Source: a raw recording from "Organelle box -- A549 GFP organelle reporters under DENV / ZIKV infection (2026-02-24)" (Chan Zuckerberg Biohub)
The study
Live A549 human lung adenocarcinoma cells, each well carrying one GFP-tagged organelle marker, were imaged in 3D every 6 h on a spinning-disk confocal, either uninfected (two wells) or infected with Dengue or Zika virus.

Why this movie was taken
It is one of 9 fields of the Zika well (D3) for this marker, part of a systematic collection and not chosen for what it shows. Companion movies cover Dengue (C3) and uninfected wells (A3, B3) at the same scale, frame spacing and fixed contrast. Left panel: GFP-tagged VPS35, marking retromer/endosomes, as a maximum projection that may not span the whole cell depth, shown with gamma 0.7; the brightest parts can saturate. Right panel: label-free phase of the same field, one plane. 0.352 µm per pixel. Only 4 frames, at 0, 6, 12 and 18 h after the first; filming began a few hours after virus was added (exact delay and dose not given). No channel reports which cells are infected. Cells can move, divide or detach unseen between frames. Bleaching, drift and focus are uncorrected; fields of one well may overlap and are not independent replicates.

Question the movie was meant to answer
Do the VPS35 signal and the appearance of the cells change over 18 h in a Zika-infected well, and if so how, compared with uninfected and Dengue wells?

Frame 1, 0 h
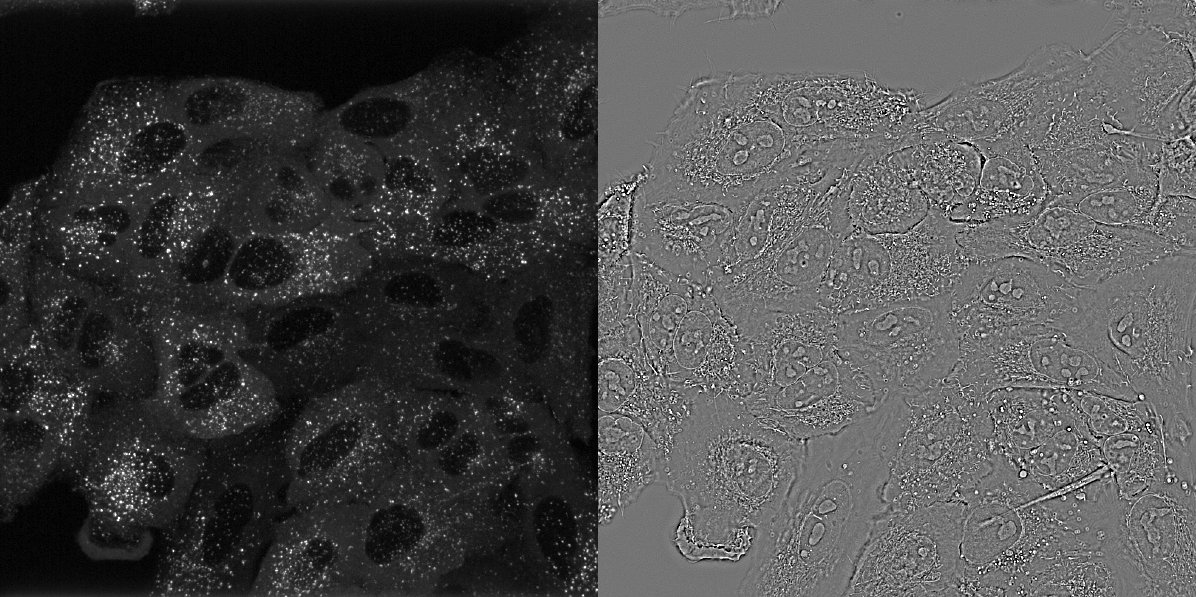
These A549 lung epithelial cells carry GFP on VPS35, the core of the retromer trimer (VPS35-VPS26-VPS29). Retromer cycles between cytosol and endosomes, where Rab7 and sorting nexins recruit it to pull receptors away from lysosomal degradation and return them to the Golgi or plasma membrane. In other work, Zika enters by endocytosis, fuses from acidified endosomes, then replicates on ER membranes that it remodels beside the nucleus. The experiment asks whether that takeover changes endosome number, position or retromer loading.

At this point the retromer system looks intact: VPS35 sits on many discrete puncta above a dim cytosolic pool that is excluded from nuclei. Puncta overlying the nuclei are probably endosomes above or below them, collapsed by the projection. Cells differ widely: some hold bright, dense puncta, while neighbours have few faint ones, probably reflecting expression level as well as endosome load. One cell at the sheet's free edge gathers its endosomes beside its nucleus and extends a ruffled margin, as motile cells do.

Phase shows a spread, adherent sheet with clear nucleoli and granular cytoplasm, and several cells have paired or lobed nuclei. There is no widespread rounding or vacuolation, but early infection could look like this, so infected cells cannot be identified.

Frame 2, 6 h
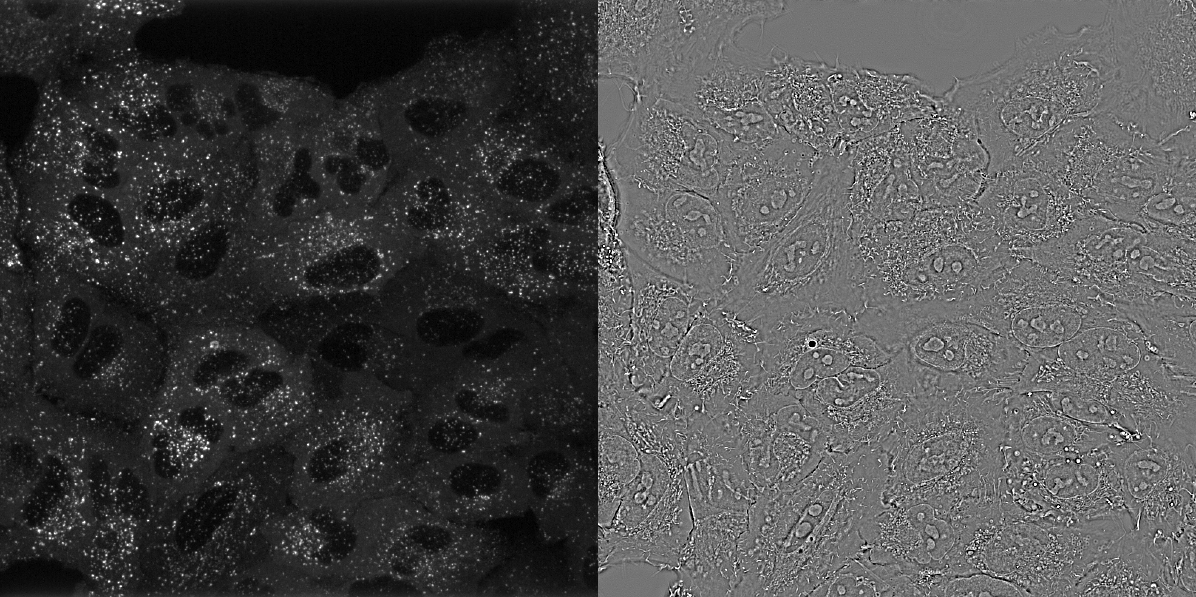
Retromer stays on endosomes through this interval: VPS35 remains in discrete puncta over a dim cytosolic pool, with no sheet-wide loss, release or clumping. Cells mainly migrate and spread, raising cover from about 85 to 92% of the field, and the ruffled edge is gone. Two rounded, granular cells that lay against each other near the upper free edge at 0 h are no longer round. Spread cells with split or many-lobed nuclear profiles now occupy that region; they could be the same pair respread after division, but the 6 h gap hides the link.

What looks like the former edge cell now abuts the paired-nucleus cell. Its bright puncta pack into the hollow of a deeply indented or divided nucleus, probably where dynein gathers endosomes around the centrosome. Clustering was already present at 0 h, but that nucleus was then a plain oval, so the hollow is new if this is the same cell. In other work most Zika-infected A549 cells gather viral replication vesicles on one side of the nucleus, at the microtubule-organizing centre, by 24 h (PMC13288479). That makes infection one possible cause here, not a demonstrated one.

The paired-nucleus cell has gained a VPS35 ring about 2–3 µm across, matching a dense round body in phase. This is probably a swollen endosome or engulfed material with retromer on its membrane. One such body does not indicate infection, and general vacuolation is still absent.

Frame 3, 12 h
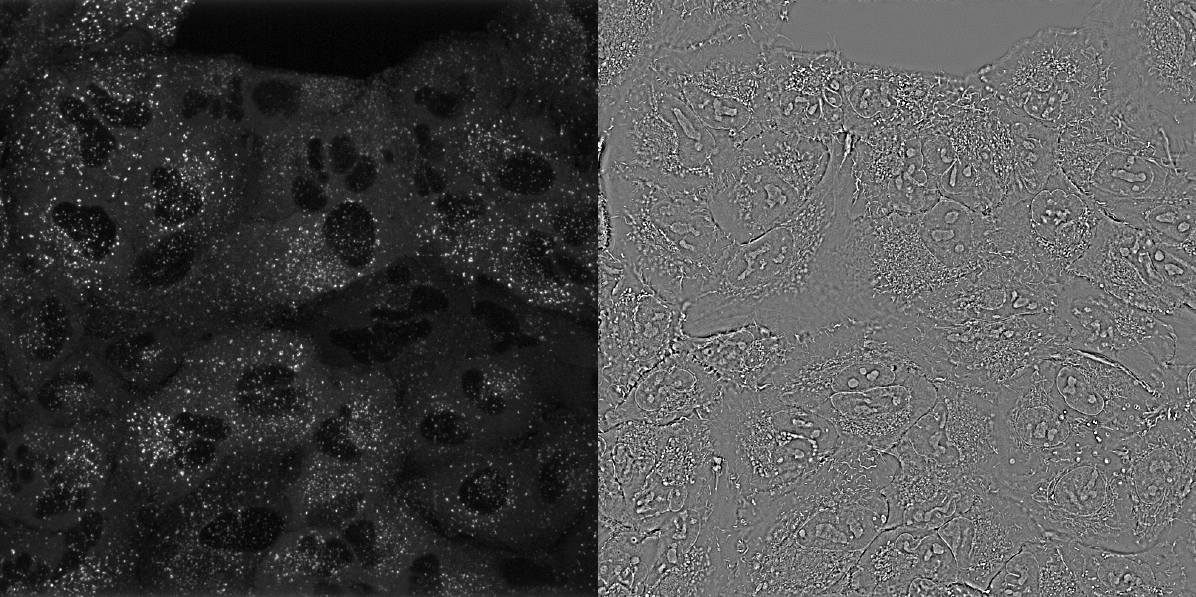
Retromer is still loaded on endosomes at 12 h, but the bright puncta have weakened. VPS35 remains punctate over a steady dim cytosolic pool, with no general dispersal, clumping or vacuolation, while the brightest tenth of puncta stand about 15% less above their surroundings than at 0 h. Puncta are as sharp as before, so focus is an unlikely cause, and three uninfected fields show no such drop by this time. Less retromer per endosome is one possibility; a change in which cells fill the field is another.

The sheet keeps migrating and spreading. Cells have closed the small gaps at its margins, and in phase a broad, smooth, granule-poor lamella now extends between cell bodies, where VPS35 puncta are sparse. Organelles there probably stay near the thicker cell centre.

The cell with packed bright puncta appears to be the same one, still beside its paired-nucleus neighbour. Its endosomes have loosened from the nuclear hollow into a broader cloud on one side of a still-lobed nucleus. That suggests a mobile perinuclear pool rather than a fixed inclusion. Several other cells also hold puncta in the notch of a bent or lobed nucleus. The neighbour's VPS35 ring and its dense phase body are no longer visible, so that compartment may have shrunk, been degraded or left the cell. None of this is specific to Zika.

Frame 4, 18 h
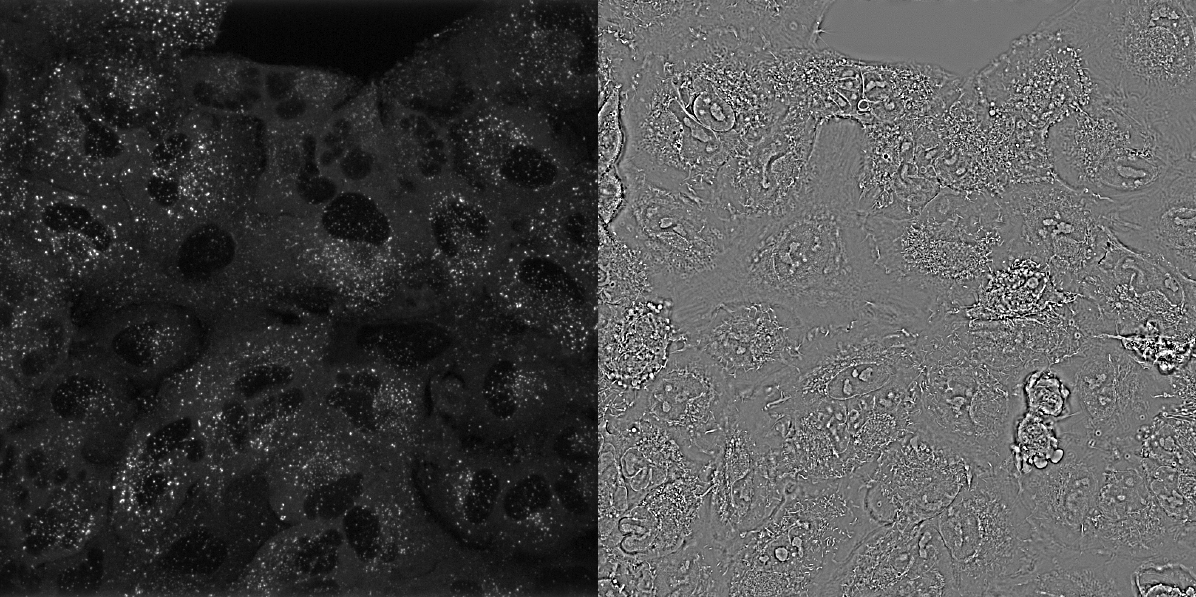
Several cells have now become compact, dense and coarsely granular in phase, while retromer stays on endosomes across the spread sheet. A stacked, blebbed pair and a shrunken, jagged body could be dying cells. Rounding for division is a real alternative, at least for the pair: an uninfected field has a similar blebbed doublet at this time, and an earlier compact doublet there was gone 6 h later, as if it had respread. Most of these bodies hold only faint, diffuse VPS35 with few puncta. The upper member of the pair shows as a dim rounded outline, so it lies at least partly within the projected planes. In other work Zika-infected A549 cells start to round at about 24 h and detach by about 60 h (PMC9431523), so early viral damage is plausible here but not shown.

Spread cells keep discrete VPS35 puncta, a dim cytosolic pool and dark nuclei. Their brightest puncta have faded further, to about 23% below 0 h, without any rise in the cytosolic pool, so there is no sign of massive retromer release. The bright-puncta cell, if correctly followed, now lines its endosomes along the outer flank of its lobed nucleus, while its neighbour's are more scattered, which supports continued repositioning. Many cells near the upper free edge now have bent, lobed or clustered nuclear profiles.

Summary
VPS35 is the core of retromer, which is recruited from the cytosol onto endosomes to rescue receptors from lysosomal degradation. From 0 to 18 h, retromer stayed on endosomes: spread cells kept discrete VPS35 puncta over a dim cytosolic pool excluded from nuclei. The bright puncta nevertheless faded step by step, ending about 23% less prominent than at 0 h, while the pool did not rise. The sheet stayed mobile and filled most of its gaps, its cover rising from about 85 to 95% of the field. One bright cell, if correctly followed, held its endosomes beside an oval nucleus at 0 h, packed them into a nuclear hollow at 6 h, loosened them at 12 h and spread them along the nuclear flank at 18 h. That suggests a mobile pool, probably positioned by dynein and kinesin. A VPS35 ring around a dense body was visible only at 6 h. At 18 h several compact, granular bodies appeared, two of them stacked and blebbed; they may be dying or rounded for division.

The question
This movie answers partly. VPS35 organisation persists, without general dispersal, clumping or vacuolation, but the brightest tenth of puncta fade to 0.77 of their 0 h contrast. The same measure ends at 0.76 in another Zika field and 0.89 in one Dengue field, against 0.92–1.03 in three uninfected fields. Focus is unlikely because puncta stay equally sharp, and ordinary bleaching should also dim the uninfected wells. Regions within a field vary widely and only six fields were compared, so this is a modest, suggestive decline, not proof of a viral effect. Cell appearance changes through constant rearrangement, more bent or lobed nuclear profiles, and dense bodies at 18 h. Similar dense or blebbed bodies also occur in uninfected fields, so they cannot be assigned to Zika. No channel identifies infected cells; scoring all fields with an infection marker would settle it.

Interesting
1. Most dense bodies at 18 h carry only faint, diffuse VPS35 with few puncta. Some may be dying and losing organised endosomes; the stacked pair could be newly divided daughters, since a similar doublet appears in an uninfected well. I am fairly sure of the weak puncta, unsure of the cause. Full-depth stacks with annexin V, a DNA dye and viral envelope staining would separate these.

2. Bent, lobed or clustered nuclear profiles seem to become commoner, especially near the upper free edge from 6 h. By a rough outline measure, 11 of 27 larger profiles were indented at 0 h and about half (16–17 of 31–32) from 6 h on. The typical profile shrank in all three infected fields and grew in all three uninfected ones. Puncta over nuclei blur the outlines, and uninfected cells can be lobed too. Still, one-sided viral replication clusters are common in Zika-infected A549 cells by 24 h (PMC13288479), so indentation by viral factories deserves a test with DNA, lamin and viral double-stranded RNA staining. Failed division or micronuclei remain possible.

3. The VPS35 ring at 6 h, about 2–3 µm across, suggests retromer on a swollen endosome or a compartment holding engulfed material. The ring and matching phase body are clear, but its identity is a guess from one example. Imaging every few minutes with Rab5, Rab7 and LAMP1 markers would show its origin and fate.

